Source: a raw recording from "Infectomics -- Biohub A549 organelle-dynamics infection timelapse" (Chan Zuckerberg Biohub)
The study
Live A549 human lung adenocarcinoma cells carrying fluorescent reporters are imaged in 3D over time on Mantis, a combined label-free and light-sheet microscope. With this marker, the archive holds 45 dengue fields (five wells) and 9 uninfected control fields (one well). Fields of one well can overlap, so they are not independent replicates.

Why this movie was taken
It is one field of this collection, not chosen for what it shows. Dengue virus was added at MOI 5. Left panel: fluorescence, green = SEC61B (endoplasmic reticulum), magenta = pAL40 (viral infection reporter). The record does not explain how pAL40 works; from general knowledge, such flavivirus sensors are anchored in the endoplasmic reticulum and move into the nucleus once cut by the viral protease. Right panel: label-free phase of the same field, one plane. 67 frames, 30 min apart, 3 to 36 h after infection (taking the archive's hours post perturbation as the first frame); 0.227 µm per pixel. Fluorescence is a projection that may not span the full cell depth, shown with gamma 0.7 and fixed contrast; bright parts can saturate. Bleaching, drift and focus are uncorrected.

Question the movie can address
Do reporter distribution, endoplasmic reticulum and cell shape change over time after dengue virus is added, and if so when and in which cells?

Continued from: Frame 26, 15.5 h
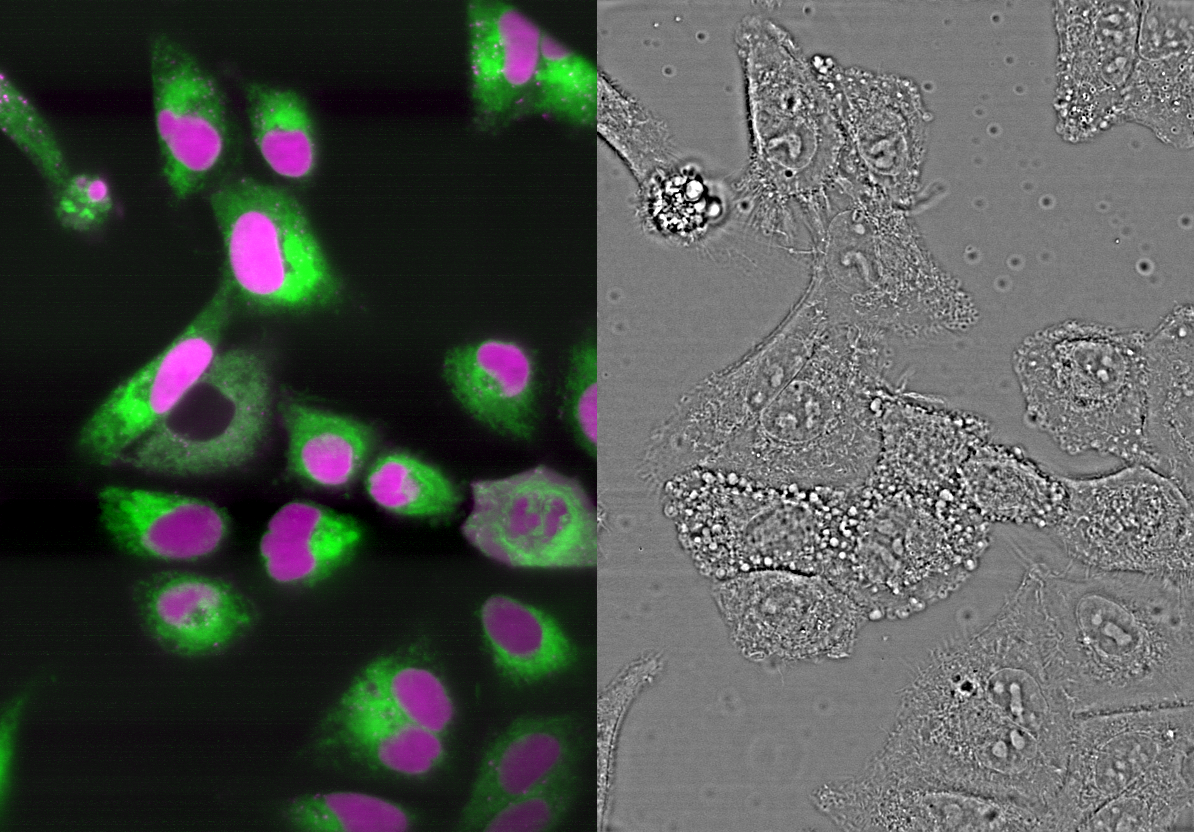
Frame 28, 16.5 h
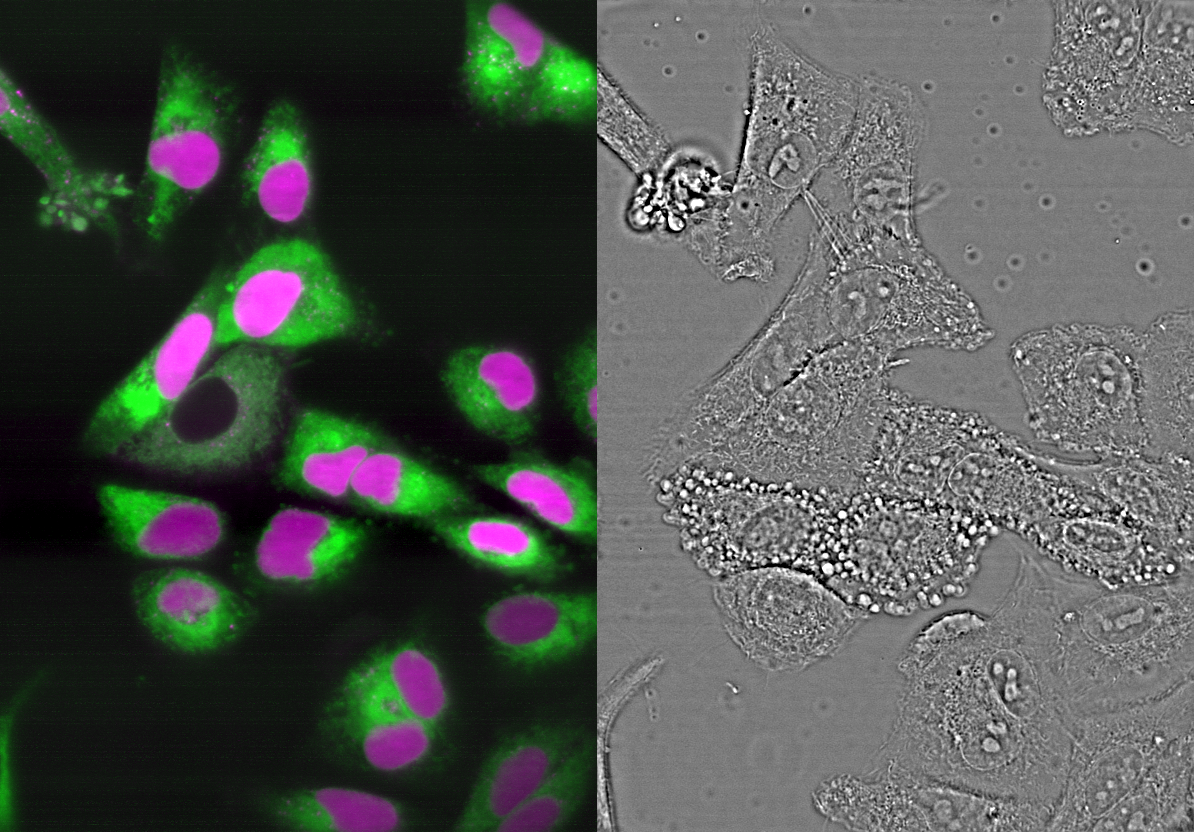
Dense ER is reversible here: in the strongly positive cell above the dark cell, the SEC61B mass beside the nucleus loosens by 16.0 h and is spread through the cytoplasm by 16.5 h, while its nucleus stays full of pAL40. A mass that can disperse is not a fixed structure, and cell shape or movement may pack it. Even so, such masses follow infection at the level of the field: SEC61B more than twice as dense as its surroundings now covers about 5% of the cell area here and 4% in a second dengue well, against under 1% in two uninfected fields. This agrees with the perinuclear ER increase reported during dengue infection [PMC9640912]. The elongated positive cell touching the dark cell keeps the bright ER patch it has carried since about 12 h.

The large mitotic cell divides into two compact, blebbing daughters at 16.0 h, with pAL40 still in their cytoplasm. By 16.5 h they have respread and their nuclei are bright, again consistent with fast re-import of cut reporter. The central daughters bring their lobed nuclei together; failed cytokinesis or simple apposition could explain this.

The dying cell breaks into SEC61B-containing blebs and its compact pAL40 body disperses, consistent with advancing apoptosis. The dark cell still excludes pAL40.

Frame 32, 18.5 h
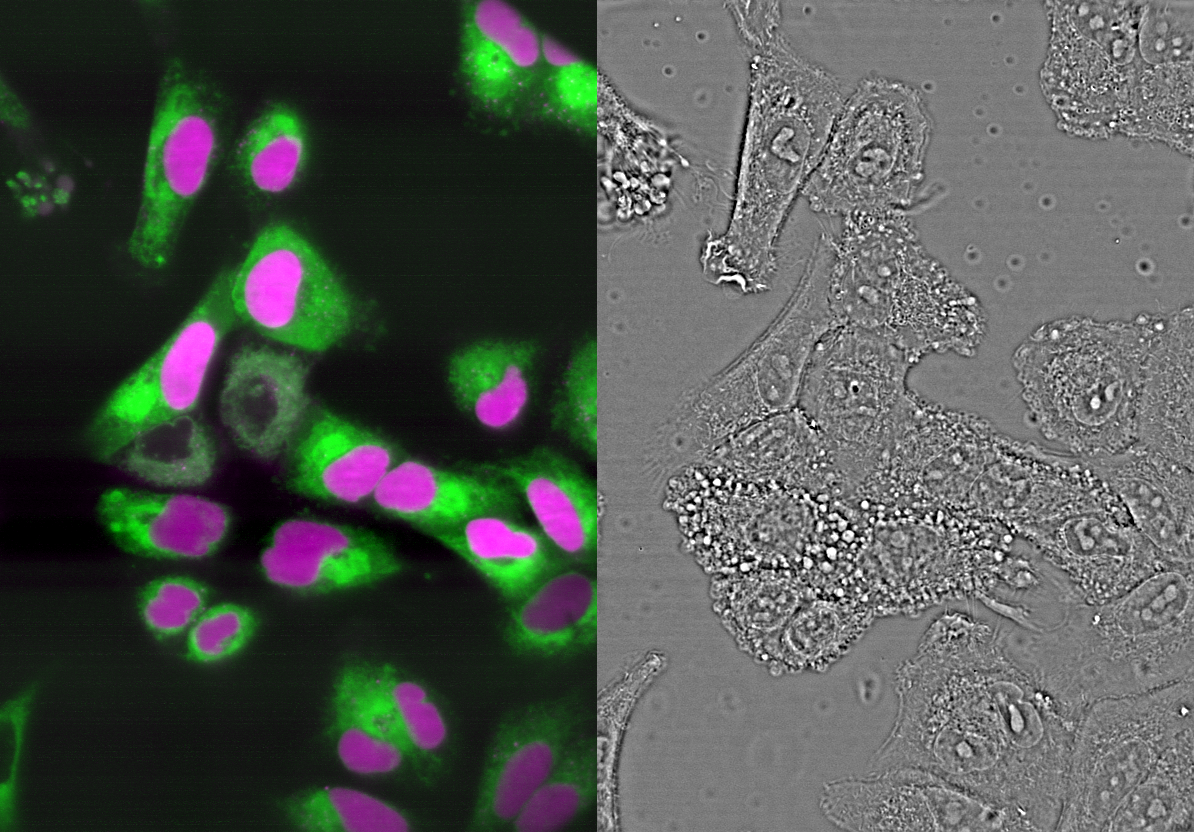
The long-dark cell divides, giving the movie an internal test of its reporter. At 17.0 h it retracts, with SEC61B strands around a clear, probably chromosomal, area; two compact daughters follow at 17.5 h. By 18.5 h both have respread with finely distributed ER and nuclei still darker than their cytoplasm, apart from faint haze. Daughters in an uninfected field likewise keep pAL40 out of their nuclei. Envelope breakdown and reassembly therefore need not fill nuclei with pAL40, which strengthens the case that positive daughters inherit or make cut reporter. These daughters probably have little viral protease activity, although infection cannot be excluded.

In contrast, the positive cell below the bead-edged pair rounds up at 17.5 h, and its two daughters already have pAL40-filled nuclei at 18.0 h.

The central daughters' nuclei smooth but stay in contact, with ER massed on opposite sides as two centrosomes would arrange it; this leaves separate daughters or failed cytokinesis open. In the isolated positive cell to their right, the nucleus bends around SEC61B-containing cytoplasm; this may be viral remodelling or ordinary centrosome-centred organisation.

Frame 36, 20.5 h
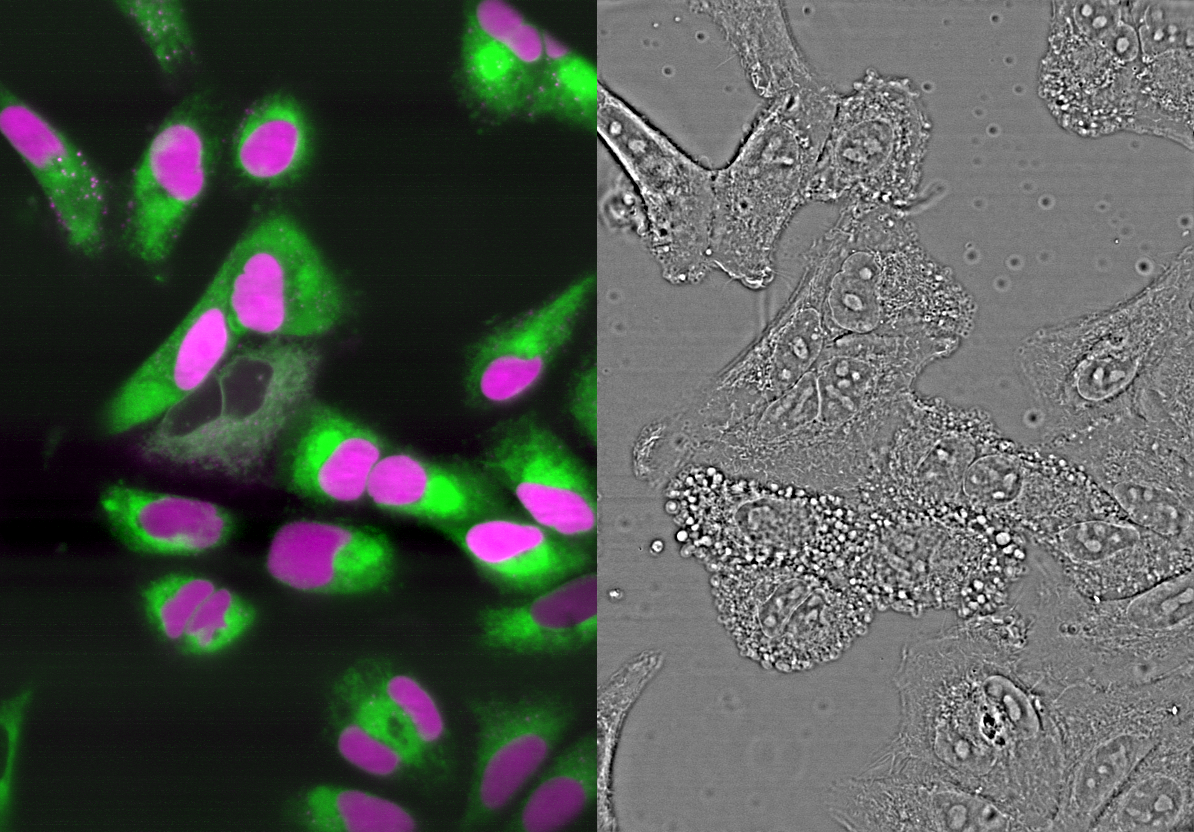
The two daughters of the long-dark cell still exclude pAL40 some three hours after division, which supports the view that they hold little active viral protease. Separate until 19.0 h, they spread back together, and from 19.5 h their nuclei abut along a thin SEC61B line, probably their nuclear envelopes, inside apparently shared ER. Failed or reversed cytokinesis would explain this, but closely overlapping cells could look similar. The positive sisters born at 18.0 h in the lower cluster also press their nuclei together by 19.5 to 20.5 h, and an earlier pair of sisters did so at 11.5 h, so reunion after division recurs in cells with and without nuclear pAL40.

Dense ER remains dynamic in positive cells. The patch in the elongated cell touching the dark daughters disperses from 19.0 h, while the right central daughter's ER mass brightens. The central nuclei stay in contact, though ER at opposite poles still fits two centrosomes. The isolated cell elongates and its nucleus largely unbends, favouring ordinary shape change over stable viral remodelling.

In the lower cell with two nuclei, a SEC61B-free hole appears between them by 20.5 h with dark, refractile granules in phase, possibly a vacuole or engulfed material. A migrating cell with nuclear pAL40 and many cytoplasmic puncta enters beside the dead cell's remains.

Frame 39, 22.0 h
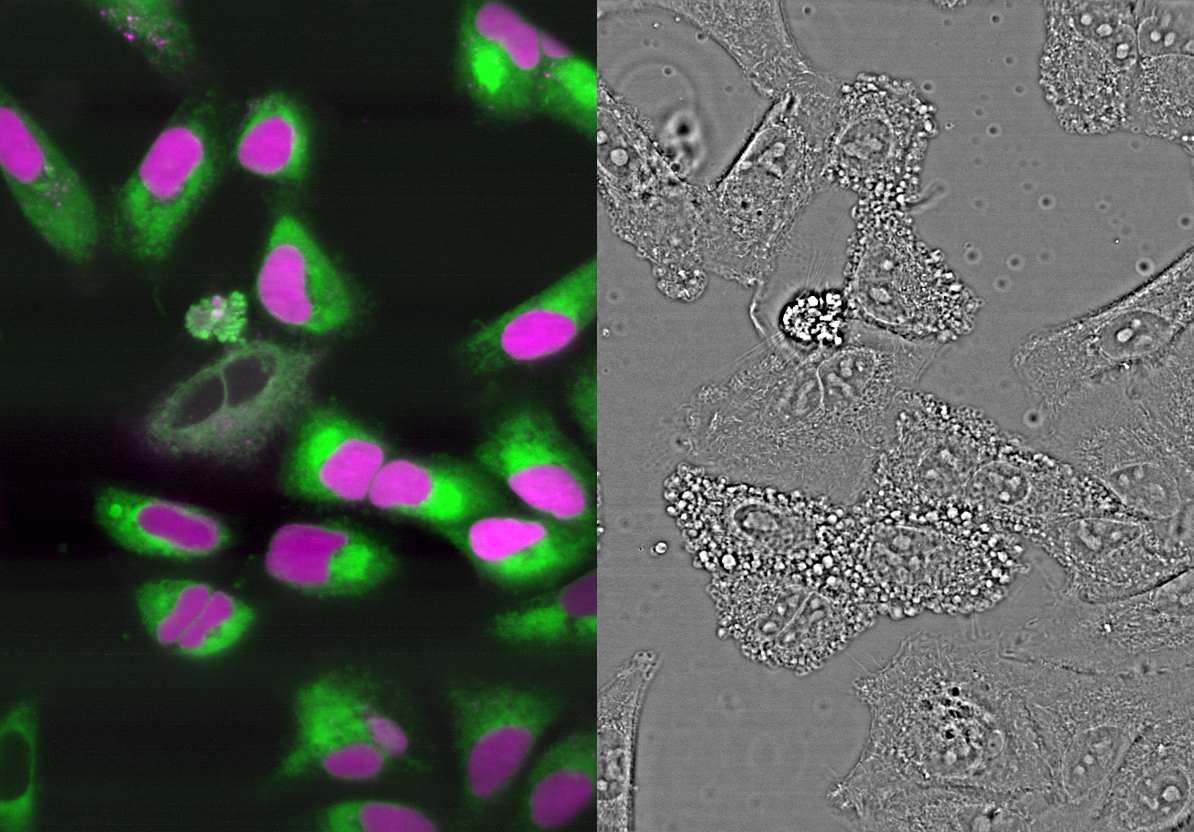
A second cell with nuclear pAL40 dies: the elongated one that touched the long-dark daughters, which is the left daughter of the other cell that filled first. Still spread at 21.0 h, it blebs and pulls in against its sister by 21.5 h with its nucleus full of reporter, then is a refractile ball of SEC61B-containing blebs at 22.0 h with only small pAL40 remnants. The soluble nuclear pool probably escapes as the nucleus breaks down, and the pace again resembles apoptosis. Both deaths have now fallen in the two lineages whose reporter responded first, which makes a viral cause more plausible than positivity alone would, though two deaths could still be chance. This cell's ER patch had already dispersed, so dense ER does not mark imminent death.

The long-dark pair stays negative and flat beside the corpse, its abutting nuclei still sharing one ER network, which favours a binucleate cell.

In the lower two-nucleus cell, the SEC61B-free hole closes while dark granules persist and spread, weakening the single-vacuole idea. One of its nuclei looks smaller and dimmer by 22.0 h, through reporter loss or movement out of the projection.

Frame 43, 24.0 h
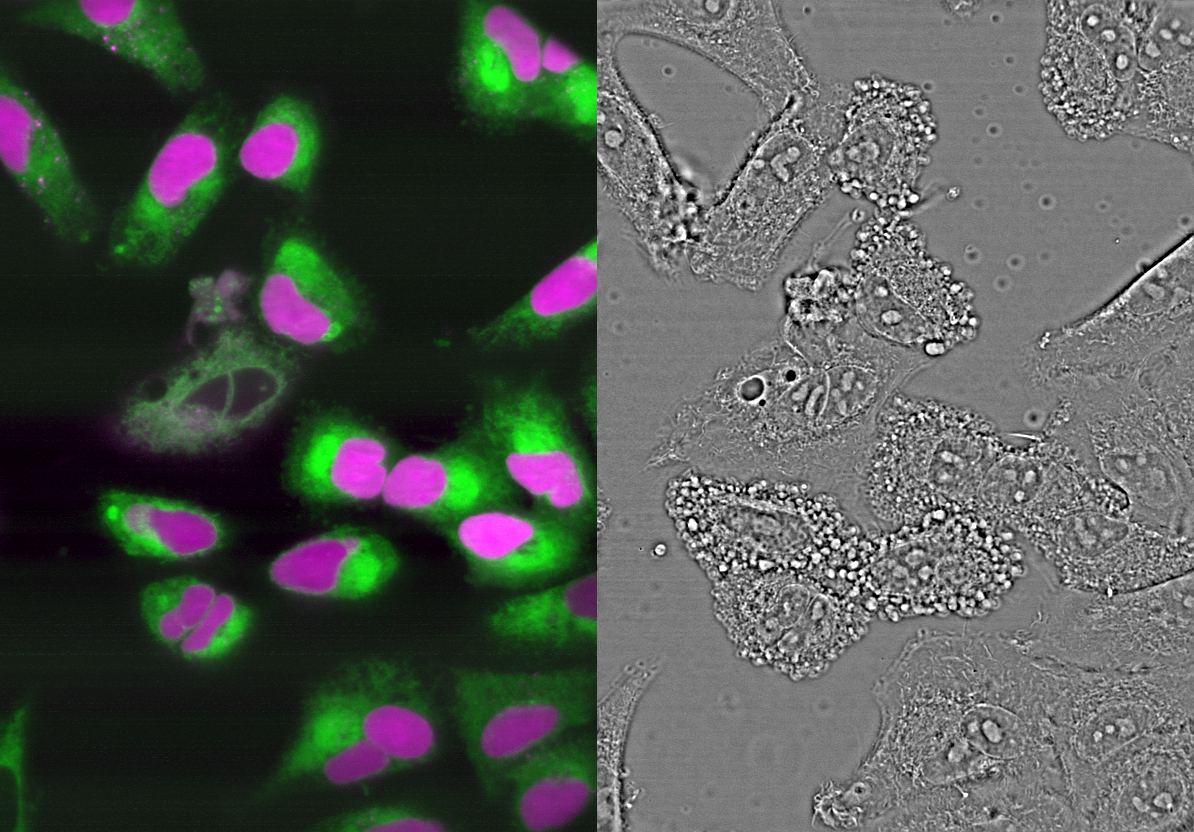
Nuclei in several pAL40-positive cells deform where they meet dense ER. The cell above the long-dark pair keeps its nucleus curved around SEC61B and, from 23.0 h, forms a small SEC61B-bright ring at one nuclear end; the right-hand nucleus and the left central one become notched by 24.0 h. Viral membrane remodelling could contribute, but cytoskeletal forces can indent nuclei too, and earlier bends relaxed. In the left cell of the lower cluster, SEC61B and pAL40 haze mix beside a shortened nucleus at 24.0 h, through overlap or local envelope failure.

The corpse loses most of its SEC61B by 22.5 h and leaves a faint, pAL40-tinged remnant, suggesting post-apoptotic breakdown. Beside it, the still-negative binucleate cell shows a large vacuole and a smaller dark one at 24.0 h; engulfed debris is possible, but uptake is not seen.

In the lower two-nucleus cell, the dim nucleus regains size and pAL40 as the dark granules clear, so projection or temporary deformation explains its dimming better than lasting reporter loss.

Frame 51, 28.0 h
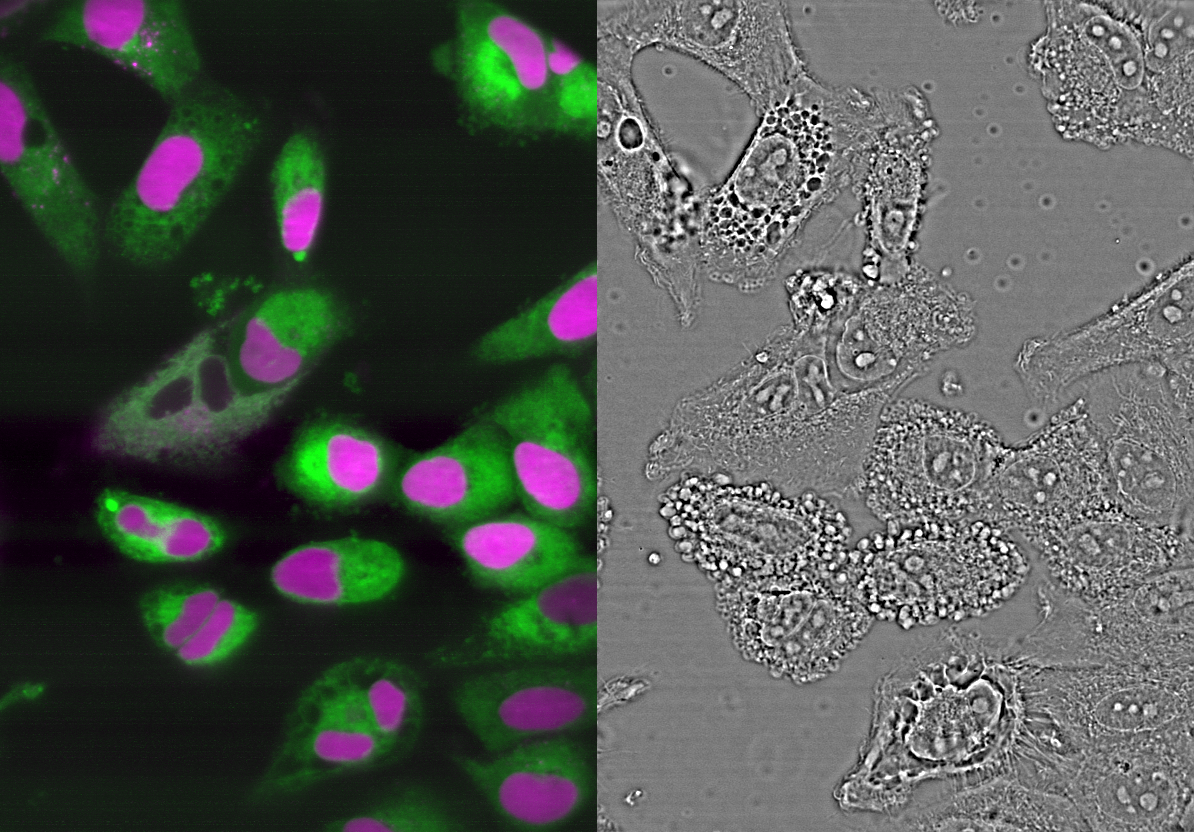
Watery vacuolation is now the main stress response, but it is not exclusive to cells with nuclear pAL40. The still-negative binucleate cell has several SEC61B-free vacuoles at 24.5 h and has cleared them by 25.5 h, so swelling can reverse and need not reflect detectable viral protease. In positive cells it comes later: the large lower two-nucleus cell fills with vacuoles by 26.5 h, then retracts on fibres with smaller nuclei by 28.0 h. A spread upper cell becomes densely vacuolated at 27.5–28.0 h. Swollen endosomes or lysosomes, or dilated ER, could explain this. A few vacuoles also come and go in uninfected cells, so swelling itself is not viral, although none in two uninfected fields was seen to fill with vacuoles like this; infection and light stress may both contribute.

ER packing still fluctuates. The central daughters' notched nuclei round up and separate by 26.0 h, arguing against failed cytokinesis. The positive cell pressing onto the binucleate cell loses its SEC61B ring and spreads its ER; its nucleus deforms, probably under contact, and loses about a third of its pAL40 signal between 25.0 and 28.0 h while neighbours stay bright. The shortened nucleus in the lower cluster now shows two pAL40-filled lobes, but fragmentation is unproven.

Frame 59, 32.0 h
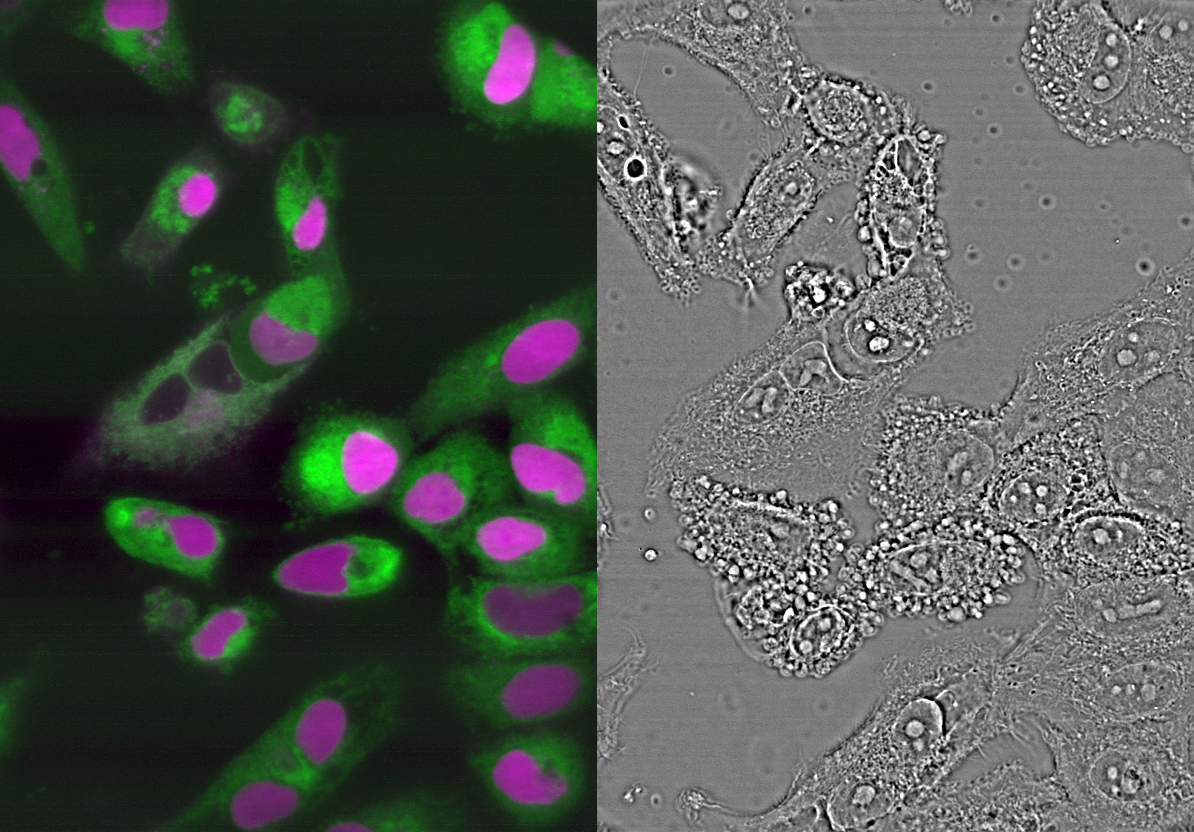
Watery vacuolation proves survivable in cells with nuclear pAL40. The densely vacuolated upper cell loses most of its vacuoles by 30.0 h and enters mitosis by 30.5 h, releasing pAL40 among SEC61B strands. Two daughters are present at 31.5 h, but only one refills its nucleus by 32.0 h; the other remains small, with clumped SEC61B and little nuclear pAL40. Delayed or faulty envelope rebuilding, unequal inheritance or early damage could explain this. The large lower two-nucleus cell also clears its vacuoles and respreads. Meanwhile, the narrow upper cell develops large SEC61B-free vacuoles by 31.5 h and its nucleus shrinks.

In the lower cluster, one of the two sister nuclei pressed together since about 20 h loses pAL40 abruptly at 30.5 h as its surroundings round up and lose SEC61B, while the other stays positive. One partner probably died, which favours two apposed cells over fusion for this pair. The long-dark binucleate cell still excludes pAL40, so 32 h after virus was added the response remains uneven.

